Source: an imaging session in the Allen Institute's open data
# A motor cortex that flashes every two seconds, and the neuron that rides the flashes

The mouse in this session was asked to earn water with one neuron in its motor cortex, and it succeeded on 68 of 69 trials. The score hides something odd. About every two seconds, the sampled patch of cortex lit up all at once, fell dark, and lit up again. These flashes were there before the task began. They resemble the brief epileptiform discharges known from some mouse lines that carry a calcium indicator.

The flashes ran through everything else. Three quarters of the movement of the water spout came just after them, nearly twice the chance level. They stopped when the mouse drank. Once the task was under way, a few cells, including the one that earned the water, began to answer them with a burst a fifth of a second later. The session shows a probably abnormal rhythm helping to drive a brain-computer interface, and it shows that flashes of the same size can be followed by very different amounts of firing a few minutes apart.

## The circuit and the task

Layer 2/3 of primary motor cortex is a network of interconnected excitatory neurons, held in check by local inhibition. It receives input from the thalamus and other cortical areas and feeds the deeper layers that send commands out of the cortex. The cell bodies sit in neuropil, a dense felt of axons and dendrites.

In this seven-month-old female mouse, excitatory neurons made GCaMP6s, a protein that brightens when firing lets calcium in (genotype Slc17a7-Cre; Camk2a-tTA; Ai94). A two-photon microscope followed 24 hand-picked cells, 125 µm deep, about 19 times a second. It did so for five minutes before the task and for nearly 16 minutes of the task. Each cell's signal includes light from the neuropil around it. Brightening is given here as a percentage of a cell's baseline before the task.

One cell, the conditioned cell, controlled a motorised spout. After a tone, the spout stepped towards the mouse whenever that cell's brightness exceeded a fixed threshold, and it stepped faster the brighter the cell was. Nine steps within ten seconds brought water within reach. The next trial could not start until the cell had stayed below threshold for half a second. In this kind of task, mice typically improve over tens of trials, and the conditioned cell changes more than most of its neighbours (Daie and colleagues, 2026, bioRxiv preprint).

As part of a photostimulation protocol, the rig also issued a command for 1 to 5 s of blue light after every trial, starting 2.25 s after the reward. The records do not say whether any light reached the brain, or what was in two injections made there three months earlier.

## The tissue flashes in an all-or-none way

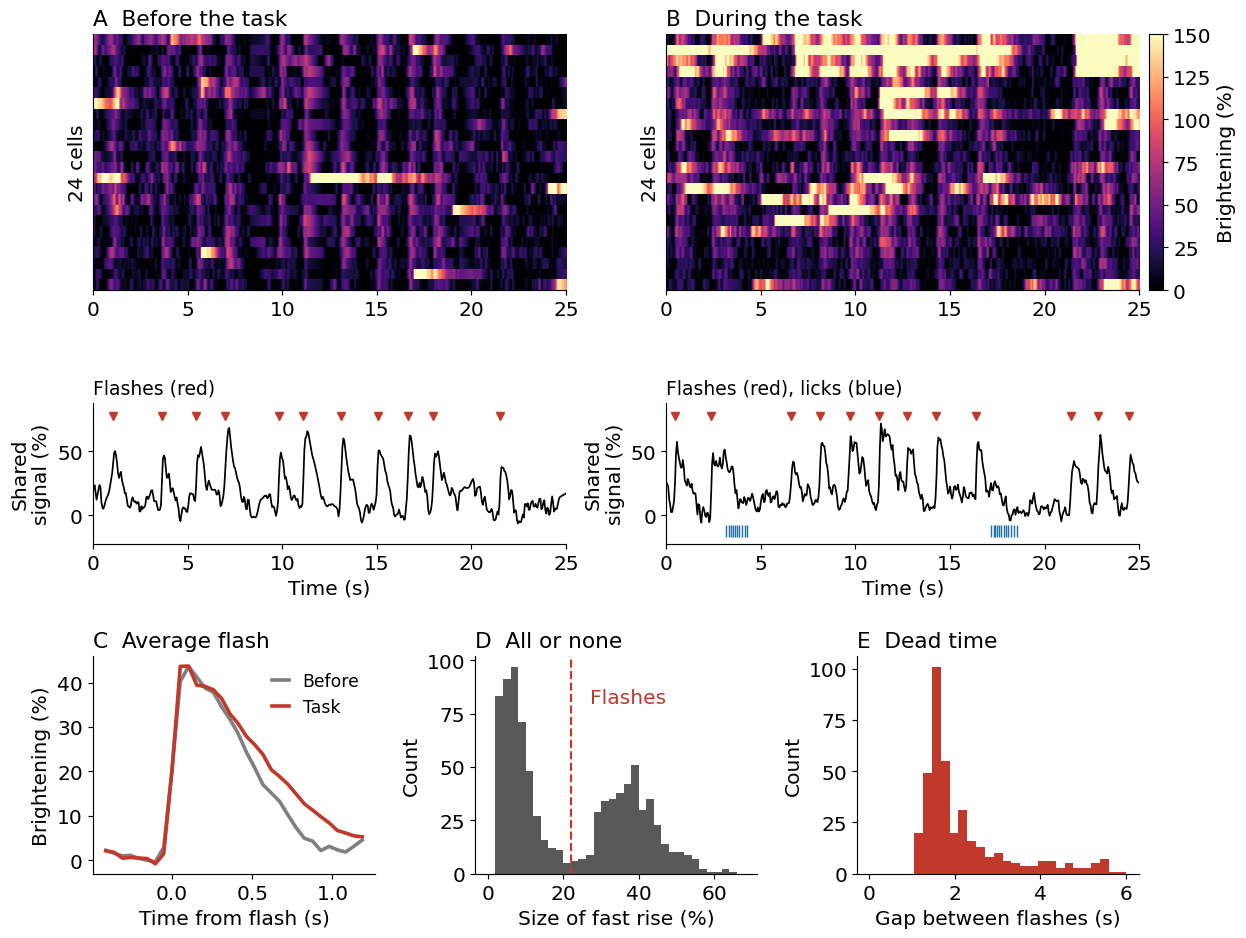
The flashes appear as vertical stripes across all the cells (A, B), quite unlike the long, bright bursts of single neurons. The shared signal beneath the stripes is the median of twelve mostly quiet cells. It rose by about 44% within a tenth of a second and had fallen halfway back by about 0.6 s (C). The flash showed in every one of the 24 cells, with average jumps of 26% to 62%. The other twelve cells, taken alone, revealed 91% of the same flashes.

There were 396 flashes during the task and 132 before it, or 25 and 26 a minute, although gaps in the earlier recording probably hid a few. They formed a size class of their own, with few events of intermediate size (D). The median gap between flashes was 1.8 s, and during the task hardly any was shorter than 1.1 s (E). Randomly timed events at this rate would leave a third of the gaps under one second. The flashes did not tire: they averaged 48% after short gaps and 38% after long ones, and they grew slightly over the session.

For a typical cell, the flashes mattered more than the task did. Their timing predicted 10% of its fluctuation in held-out stretches of the recording, against 5% for tones, rewards and licks together. The median correlation between pairs of cells fell from 0.17 to 0.08 when the moments around flashes were left out.

The light of the flash probably comes mostly from neuropil. Cells that otherwise did almost nothing showed it at full size, and the large bursts of ordinary cells were no more likely at flash onset than at other times. A flicker of the laser would multiply whatever brightness was present, yet a flash added about the same amount of light when a cell was already twice as bright. Brain movement is a poor explanation too, because the brain, tracked about once a second, moved less around flashes than between them.

The closest known match is the activity described by Steinmetz and colleagues (2017, eNeuro) in several GCaMP6 mouse lines. Their events were large and stereotyped, came 6 to 30 times a minute with a dead time of 0.5 to 1 s, and were strongest in somatosensory, motor and frontal cortex. Electrically they resembled interictal spikes, the brief discharges that occur between seizures. Those authors suspected broad expression of the indicator during development. They saw the events mainly in a different genotype, and only occasionally in close relatives of this one, so the earlier surgery and injections are also possible causes here. With no electrical recording, "epileptiform" is a likely reading and not a diagnosis. The all-or-none size and the dead time suggest runaway excitation that is cut off by inhibition and needs a second to recover.

## A few cells fire a fifth of a second later, mainly during the task

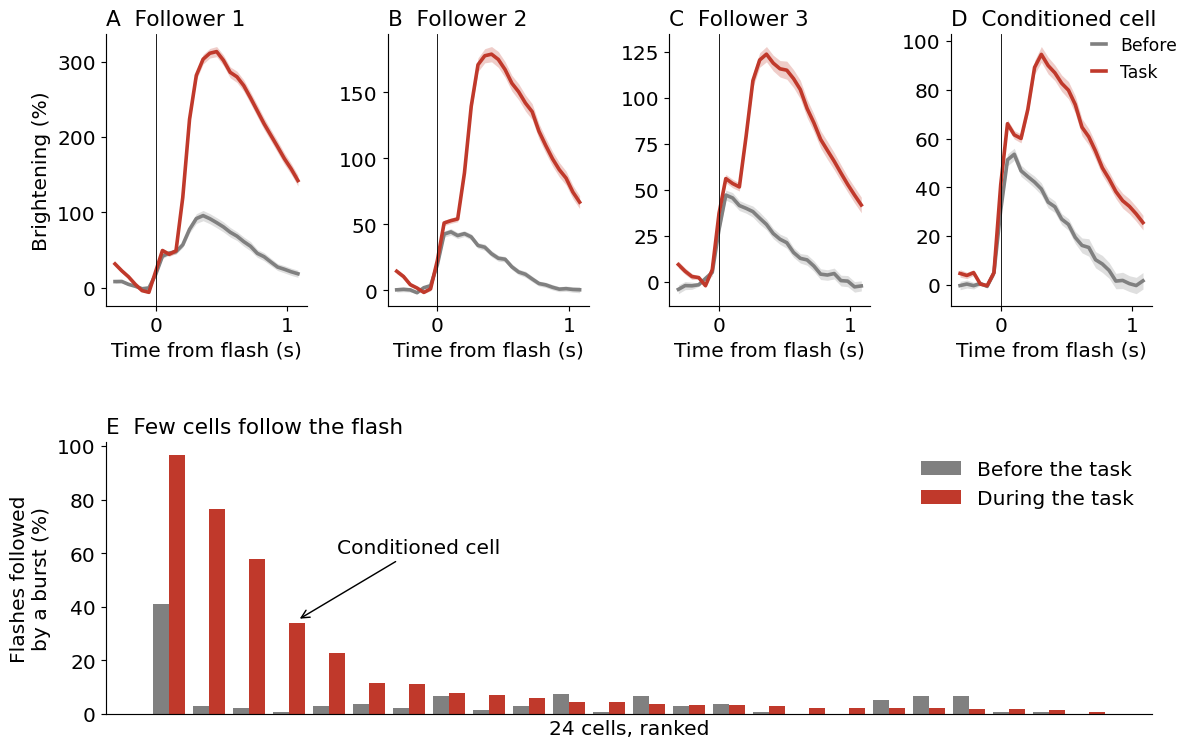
Four cells stood out by answering the flash in two stages (A to D). They first showed the jump that every cell showed. Their signal then held flat for about a tenth of a second. About 0.2 s after flash onset it rose again, this time presumably from the cell's own firing. In the strongest of these followers, the second rise averaged 265% of baseline, about six times the size of the flash itself.

During the task, the three main followers burst after 97%, 77% and 58% of flashes, and the conditioned cell after 34% (E). A burst here means a second rise of more than half the baseline brightness. A fifth cell followed 23% of flashes, and the remaining nineteen followed 11% or fewer. In the four leading cells, 65% to 81% of all bursts fell in a narrow window after a flash that made up only 13% of the time.

The surprise is that this response was largely missing minutes earlier. Before the task, the same four cells followed 41%, 3%, 2% and 1% of flashes. The flashes had nearly the same size and rate in both periods. What changed was how readily these cells answered them. The cells had not simply drifted into view: the brain shifted about 4 µm early in the task, but the bursts persisted after it had moved most of the way back.

The change was quick. The strongest follower was at full strength within the first half minute of the task. The other two main followers were still weak or silent then, and joined in soon afterwards. That staggered start, with their nearly independent frame-to-frame noise, argues against their being one cell counted three times. Once recruited, these three answered flashes about as strongly between trials as within them.

Other work suggests a mechanism for the delay. In awake mice, a brief electrical pulse to the deep layers of cortex causes a volley of spikes, about 125 ms of silence, and then a rebound at about 180 ms, led by bursts in the thalamus (Claar and colleagues, 2023, eLife). The jump, pause and burst seen here have nearly the same timing. My guess is that each flash sets off such a loop, and that the task either strengthens the rebound or brings a few cells close enough to threshold for it to fire them. The speed of the change suggests a shift in brain state, but arousal was not measured, and in that study running weakened the rebound. The second and third followers joined only after the first rewards and light commands, so either could have contributed, as could training on earlier days.

## Flashes stop while the mouse drinks

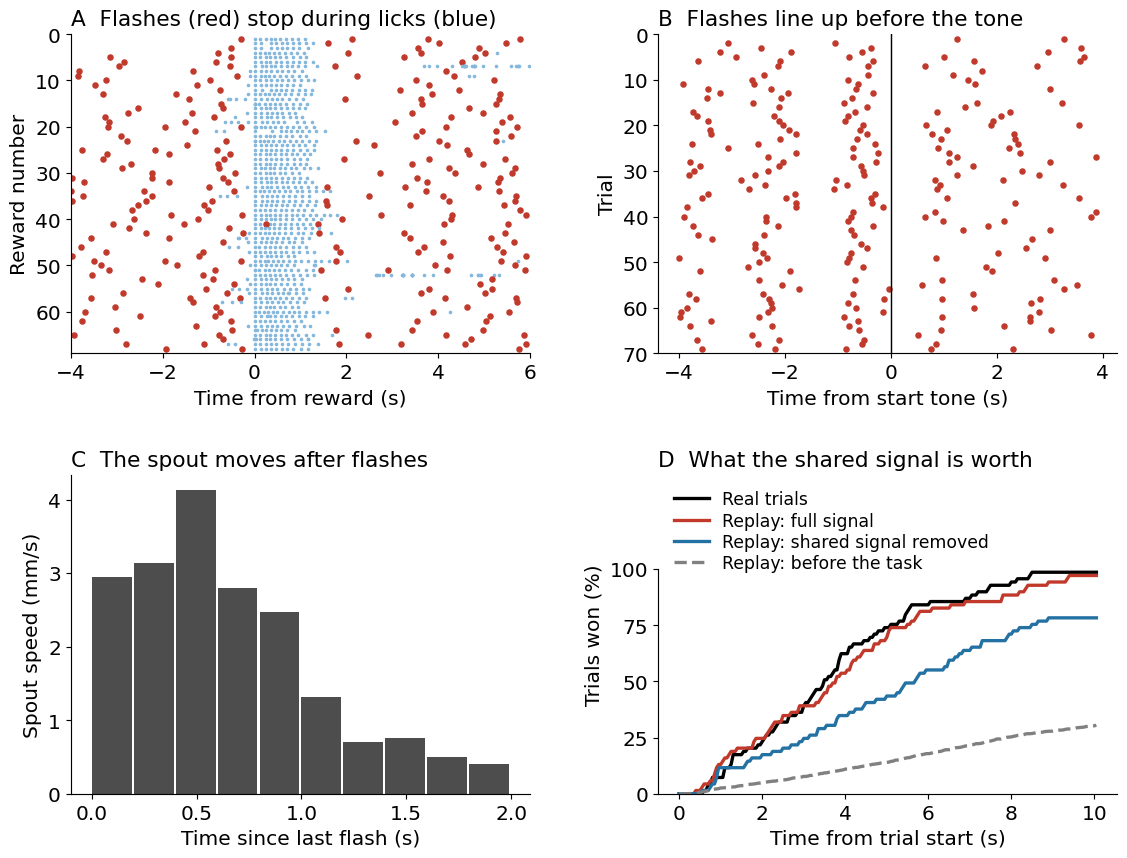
After each reward the mouse licked for about 1.2 s, at nearly eight licks a second, and the flashes stopped (A). Across all 68 rewards, just one flash began in the following 1.3 s, where chance predicts 37. The dead time cannot account for this. Allowing for it, the session's 117 seconds of licking should have held about 99 flashes, and they held 7. Licking away from rewards held none, but it totalled only about six seconds, too little to separate firmly the effect of licking from that of water.

Flashes were most frequent while the mouse waited between trials, at 36 a minute, compared with 24 a minute during trials. Even away from rewards, they favoured stillness. A flash occurred in 65% of the roughly one-second intervals in which the brain was steadiest, and in 43% of those in which it moved most. The longest pause, 14.6 s, came with a bout of extra licking and large brain movements.

Acetylcholine and noradrenaline fibres across the cortex become more active with arousal and movement (Collins and colleagues, 2023, eLife). A plausible account is that this active state keeps the network from firing in unison. A flash, for its part, may even provoke a lick. Of 23 stray bouts of licking, mostly of one or two licks, 14 began within 0.6 s after a flash, about twice the chance level. A second lull in the flashes, two to three seconds after reward, coincided with the start of the light command and cannot be separated from it. The pause during drinking came before that command.

## The flashes move the spout

The spout followed the conditioned cell's signal far more closely than that of any other cell, so the interface worked as designed. But it could not tell the cell's own light from the neuropil's. The signal was above threshold just before 24% of flashes and just after 94% of them. Even before the task, when the cell hardly fired, 73% of flashes lifted it over the level later used as threshold.

As a result, 76% of the spout's 619 steps came within one second after a flash, against 42% expected by chance (95% range 37% to 48%). The spout moved about four times faster in that second than at other times (C in the figure above). The session's only miss began inside the longest pause in the flashes, although the brain was also moving strongly then.

A flash could therefore push twice, first with the shared light and then, after about one in five flashes during trials, with a real burst. The shared signal supplied roughly 40% to 50% of the above-threshold drive during trials. Replaying the recorded signal through a model of the spout wins 67 of 69 trials in a median of 3.8 s, close to the real 68 and 3.5 s. With the shared signal removed, and no chance for the mouse to compensate, it wins 54 and takes 5.7 s (D).

The flashes were not the whole story, however. Activity from before the task, with just as many flashes, wins only about 30% of replayed trials. The conditioned cell's own activity, meaning its brightening with the shared signal removed, averaged 15% before the task and 59% during it. It had already reached 56% over the first ten trials. Near-perfect success came from a more active cell sitting on top of a flashing background.

## The cortex seems to predict the tone, largely because it schedules it

Of the 68 tones after the first, 59 (87%) were preceded by a flash within one second, typically by 0.65 s (B in the figure above). In a trial average this looks like preparation for the coming trial. It is not a response to the spout being pulled back, since only four of these flashes began after that movement started.

Nearly all of it follows from the rule for starting a trial. The conditioned cell had to be quiet for half a second, which tended to happen in the trough between flashes. The tone came about 0.76 s later, by which time the next flash had usually arrived. The same rule, applied at other moments between trials, puts a flash before about 80% of imaginary tones, compared with 55% with no rule. The remaining difference is within chance, so the timing of the flashes is no evidence of anticipation.

There was no sign that the tone summoned the conditioned cell. Replayed trials started at random moments, under the same quiet rule, were won 96% of the time in a median of 3.3 s. That is no slower than replays from the real tones. The cell was active enough to win at almost any time, and its activity between trials stretched the wait for the next one to as much as 18 s.

## The conditioned cell improved for three minutes, then fell back

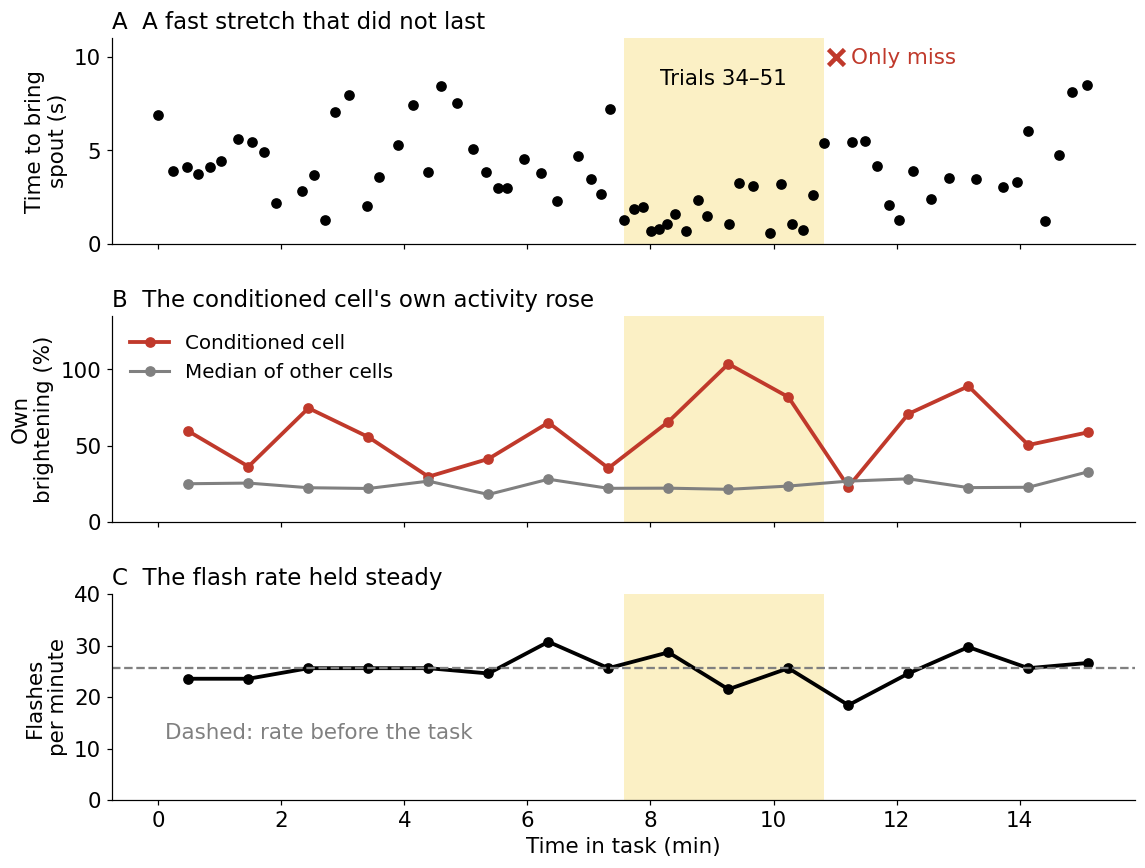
The spout took a median of 4.1 s to arrive on trials 1 to 33, 1.4 s on trials 34 to 51, and 4.0 s after that (A). I chose these boundaries after seeing the data, but none of 2,000 shuffles of trial order produced so marked a fast stretch. The first 40 trials alone would look like ordinary learning (rank correlation of time with trial number, −0.48). Over all 69, the trend was not reliable (−0.18).

The gain came from the cell and not from extra flashes. Across the three stretches its own activity averaged 50%, 80% and 59% (B), and it burst after 27%, 46% and 37% of flashes. The flash rate stayed at 25 to 26 a minute (C). The typical neighbour did not change, although two cells rose slightly more than the conditioned cell relative to their usual variation.

Much of the speed was a head start. The cell burst after the last flash before the tone on about two thirds of the fast trials, against under a fifth of the others, so it was often already bright when the trial began. After other flashes, its bursts were little more frequent than in the rest of the session. Because the stretch was picked for its speed, this does not show that the mouse timed the bursts.

The fast stretch ended with the bout of movement and the single miss. The brain then settled about 4 µm to one side, but the cell's largest bursts were no smaller afterwards, so it had not simply slipped out of view. Trials three times faster had raised the reward rate by only about a quarter, because most of the time was spent between trials. A passing state of higher excitability, too weakly rewarded to be kept, could fit these facts. So could a briefly discovered posture or movement.

## Ordinary task signals survive underneath

With the flashes accounted for, four cells brightened after the start of a trial, by 15% to 45%. They may have been responding to the tone, to the retreating spout or to the mouse's reaction. Two of them were the cells that gained most during the fast stretch, which hints that a small group changed state together with the conditioned cell. At least three cells besides the conditioned one brightened around the arrival of water.

Information about the task was thinly spread. On held-out data, one cell could tell apart trial, drinking and waiting with 38% accuracy, where chance is 33%. Eight cells reached 53%, and all 23 unconditioned cells reached 67%. Brain movement alone did about as well, at 69%, and removing its contribution lowered the cells to 58%. The mouse evidently moved differently in each phase, and these cells may report that movement as much as anything about the task.

## What this session can and cannot say

This is one mouse on one day, with 24 selected cells whose positions were not available. The fraction of followers in the wider network is unknown, as is whether they cluster. The measurements are firm on three points: the flashes existed, they stopped during drinking, and a few cells answered them far more strongly during the task. Their epileptiform nature and the thalamic rebound are inferences from other work. If those inferences hold, the mouse may not have needed to build a new command for its conditioned cell. A strong input was already arriving every two seconds, and about two thirds of the cell's bursts came in its wake.

